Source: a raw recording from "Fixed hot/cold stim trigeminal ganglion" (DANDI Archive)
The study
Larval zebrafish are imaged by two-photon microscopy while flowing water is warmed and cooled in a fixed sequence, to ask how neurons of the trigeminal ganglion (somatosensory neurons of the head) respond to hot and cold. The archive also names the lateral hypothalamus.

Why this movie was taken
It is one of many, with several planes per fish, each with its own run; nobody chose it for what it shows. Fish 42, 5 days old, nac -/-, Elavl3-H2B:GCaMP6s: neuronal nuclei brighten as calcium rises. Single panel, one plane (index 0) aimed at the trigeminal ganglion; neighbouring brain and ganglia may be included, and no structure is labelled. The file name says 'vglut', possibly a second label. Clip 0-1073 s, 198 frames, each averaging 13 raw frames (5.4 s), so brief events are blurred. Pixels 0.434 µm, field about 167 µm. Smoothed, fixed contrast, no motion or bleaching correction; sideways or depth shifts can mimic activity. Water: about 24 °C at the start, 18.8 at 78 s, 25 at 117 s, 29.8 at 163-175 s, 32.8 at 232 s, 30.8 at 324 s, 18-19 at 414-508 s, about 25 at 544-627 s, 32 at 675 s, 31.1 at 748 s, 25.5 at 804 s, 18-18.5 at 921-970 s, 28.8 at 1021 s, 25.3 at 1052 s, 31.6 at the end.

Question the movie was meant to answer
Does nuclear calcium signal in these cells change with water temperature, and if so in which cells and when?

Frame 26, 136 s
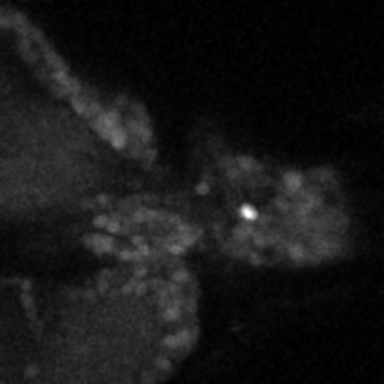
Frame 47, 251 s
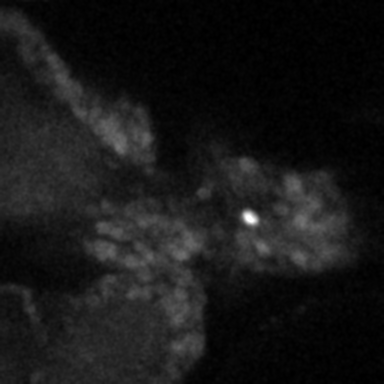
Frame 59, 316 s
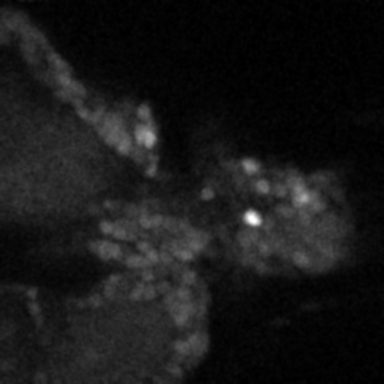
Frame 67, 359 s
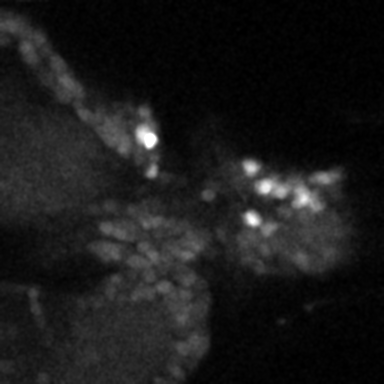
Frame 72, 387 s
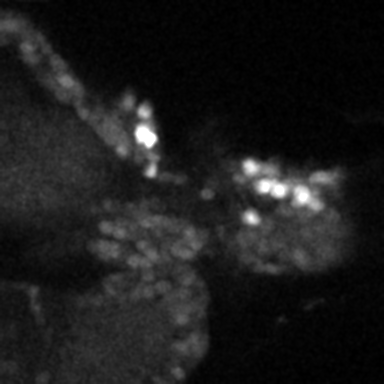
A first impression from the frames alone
Three arrivals at about 18-19 °C give three very different ganglion responses, depending on the route down. Seen: the first fall, from about 24 °C, lights two ganglion cells briefly (60 s). The second, from about 31 °C, recruits a large near-ceiling row (387-436 s). The third, from about 31 °C with a pause near 25 °C, gives an intermediate response with only a few very bright cells (899-948 s). Water temperature at the end is nearly the same each time. Inference: recruitment scales with the size of the recent drop, or with prior warming, rather than with absolute cold. The pause may let cells adapt and blunt the second step. The first cooling could also be small because the cells had not yet been warmed (priming). Depth drift before the third cooling is a serious confound.

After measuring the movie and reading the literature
Fish face neurons respond to cooling more than coldness
In larval zebrafish, most cold-responsive cells of what is presumed to be the head's sensory ganglion brighten more when water falls in one sweep from 31 to 18-19 °C than when it reaches the same cold from about 24 °C, and fade while the cold lasts, as if they compare the water with its recent past.

What cannot be tested comes first. Every run uses the same order, the second fall is both larger and faster, depth was not tracked, and only three fish were available.

The first reader saw a tiny, a huge and an intermediate response as water reached 18-19 °C from 24 °C, from 31 °C, and from 31 °C with a pause. The huge one is real. In the main movie it is 2.66 against 0.71 and 0.56 dF/F, larger than the first in 13 of 17 cells and the third in 16 of 17. Across six movies it beats the first in 120 of 139 ROIs. Choosing cells without using that fall lowers this to 94 of 121, and subtracting the local surround to 81 of 121; cells with stable baselines give 111 of 123. Fish 50 does not clearly repeat it. Three distinct sizes are not supported: the third exceeds the first in only 72 of 139. The third fall looks intermediate because it is two bumps, with fading on the pause in between (14 of 17 cells in main).

Why? At about 24-25 °C the cells are brighter when water has just fallen from 31 °C than when it has risen from 18 °C in 130 of 139 ROIs. In the fall 2 cold hold the signal drops in 133 of 139. Absolute cold with a slow sensor does not give this. A comparison with recent temperature does, and predicts the held-out second fall better than absolute temperature in 108 of 139 cells and better than pure rate in 114. When the same 30→25.8 °C drop came faster, the rise was larger in only 69 of 139, so speed alone is unlikely.

Against this reading: held-out prediction beats a flat line in just 84 of 139 cells, including 6 of 17 in main and 5 of 15 in fish 50. The second peak is underpredicted in every movie, badly in main. A signal remains at the end of the cold hold. One main cell looks primed by the earlier cycle, though some ROIs there leave the plane after about 500 s.

So recent cooling matters more than absolute cold for most cells counted; the pause-adaptation idea is favoured, priming is not. The mechanism is untested and ganglion identity is presumed. Averaging and clipping cannot create the difference; single-plane movement could add to it.

This is an expected property. Mammalian cold endings are described as detectors of change that adapt (PMC4591370). What is left as new is a larval fish example with three routes to one temperature; I found no open report, and the record holds no results. Deciding test: the same endpoint from 24, 28 and 32 °C at matched rates, shuffled, with depth tracking.

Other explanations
1. Absolute cold plus slow sensor: fails as the whole account (130/139 history test; 31/139 cells do favour it in held-out prediction). About 0.05; a static part in some cells remains possible.

2. Pure cooling rate: fall 2 is faster (about 0.13 vs 0.10 °C/s). For the same 30→25.8 °C drop, the faster fall gave the larger rise in only 69/139 cells; larger in main (12/17, p=0.009) and one other plane (15/22, p=0.016), not in four movies. The rate model loses in 114/139. A leaky rate detector is nearly the best explanation itself. About 0.1.

3. Priming by earlier warming: third>first in only 72/139. Against my reading in main: (186,268) gives 0.2 in fall 1 and 4.1 in the last step of fall 3. In fish 83 third>first in 23/36, p=0.006. About 0.1.

4. Depth drift or temperature-linked movement: real in main. Stable-baseline cells keep the effect in 111/123; other ganglion cells stay at 0.02-0.26 with no consistent order; structural correlation between arrivals is only 0.75-0.90, so movement is not excluded. About 0.07.

5. Diffuse signal from neighbours or neuropil: surround subtraction reduces agreement from 94/121 to 81/121, so it contributes.

6. Sensor brightness or nonlinearity with temperature: brightness is equal at equal temperature; nonlinearity could exaggerate fall 2. Brain control similar across arrivals in five movies (main 0.10/0.14/0.12), failed in fish 50 (0.29/0.06/-0.06).

7. Order, fatigue or bleaching: cannot be separated from history because order is fixed; small-large-small is not monotonic. About 0.05.

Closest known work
PMC4591370 (opened), nearest: mammalian cold-sensitive nerve endings respond to falling temperature, fall silent on rewarming and adapt at constant temperature; it calls them 'detectors of temperature changes rather than temperature itself', with response set by pulse size and rate, and models TRPM8 desensitisation. Same: adaptation, dependence on the drop, hysteresis. Left as new: many ganglion cells imaged at once in a larval fish, with the same endpoint reached by three routes including a pause. Mechanism is not tested here.
PMC10572325 (opened): Drosophila class III cold cells code rate of drop and adapt. Same kind, different animal and noxious range.
PMC13171105 (opened): mouse cold-selective spinal cells; remarks only that Trpm8 afferents are likely to have adapted at 25 °C.
PMC4851551 (opened, a check, searched words not found): fly cool cells, known from abstract only.
PMC3765683 (not opened): mouse Grueneberg coolness neurons.
PMC5217819 could not be opened. Mammalian spinal relative-cooling work and zebrafish trigeminal heat work are recalled from memory only and remain untested leads.

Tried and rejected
Area-over-threshold counts and peak-in-window counts: unequal windows, replaced by levels at matched temperature. Selection including fall 2: biased, so repeated without it. First model comparison: more settings in the running-average model and no surround control, so repeated per cell with equal settings. Population fits in a check were trained on falls 1 and 3 plus 540-640 s. Fading time constant: 25-49 s in five movies but 162 s in one, so only 'tens of seconds' is claimed. Proportionality to drop size: inconsistent per degree, dropped. High starting signal in planes 2-4 of fish 42 (0.40-0.46 vs 0.07 in plane 0) as carry-over from an earlier run: frame-1 structure is poor there (0.45-0.57), so not claimed. Averaging and display: 5.4 s averaging blurs onsets and the fixed contrast clips fall 2, neither can create a larger fall 2; a single plane without depth correction could in part.

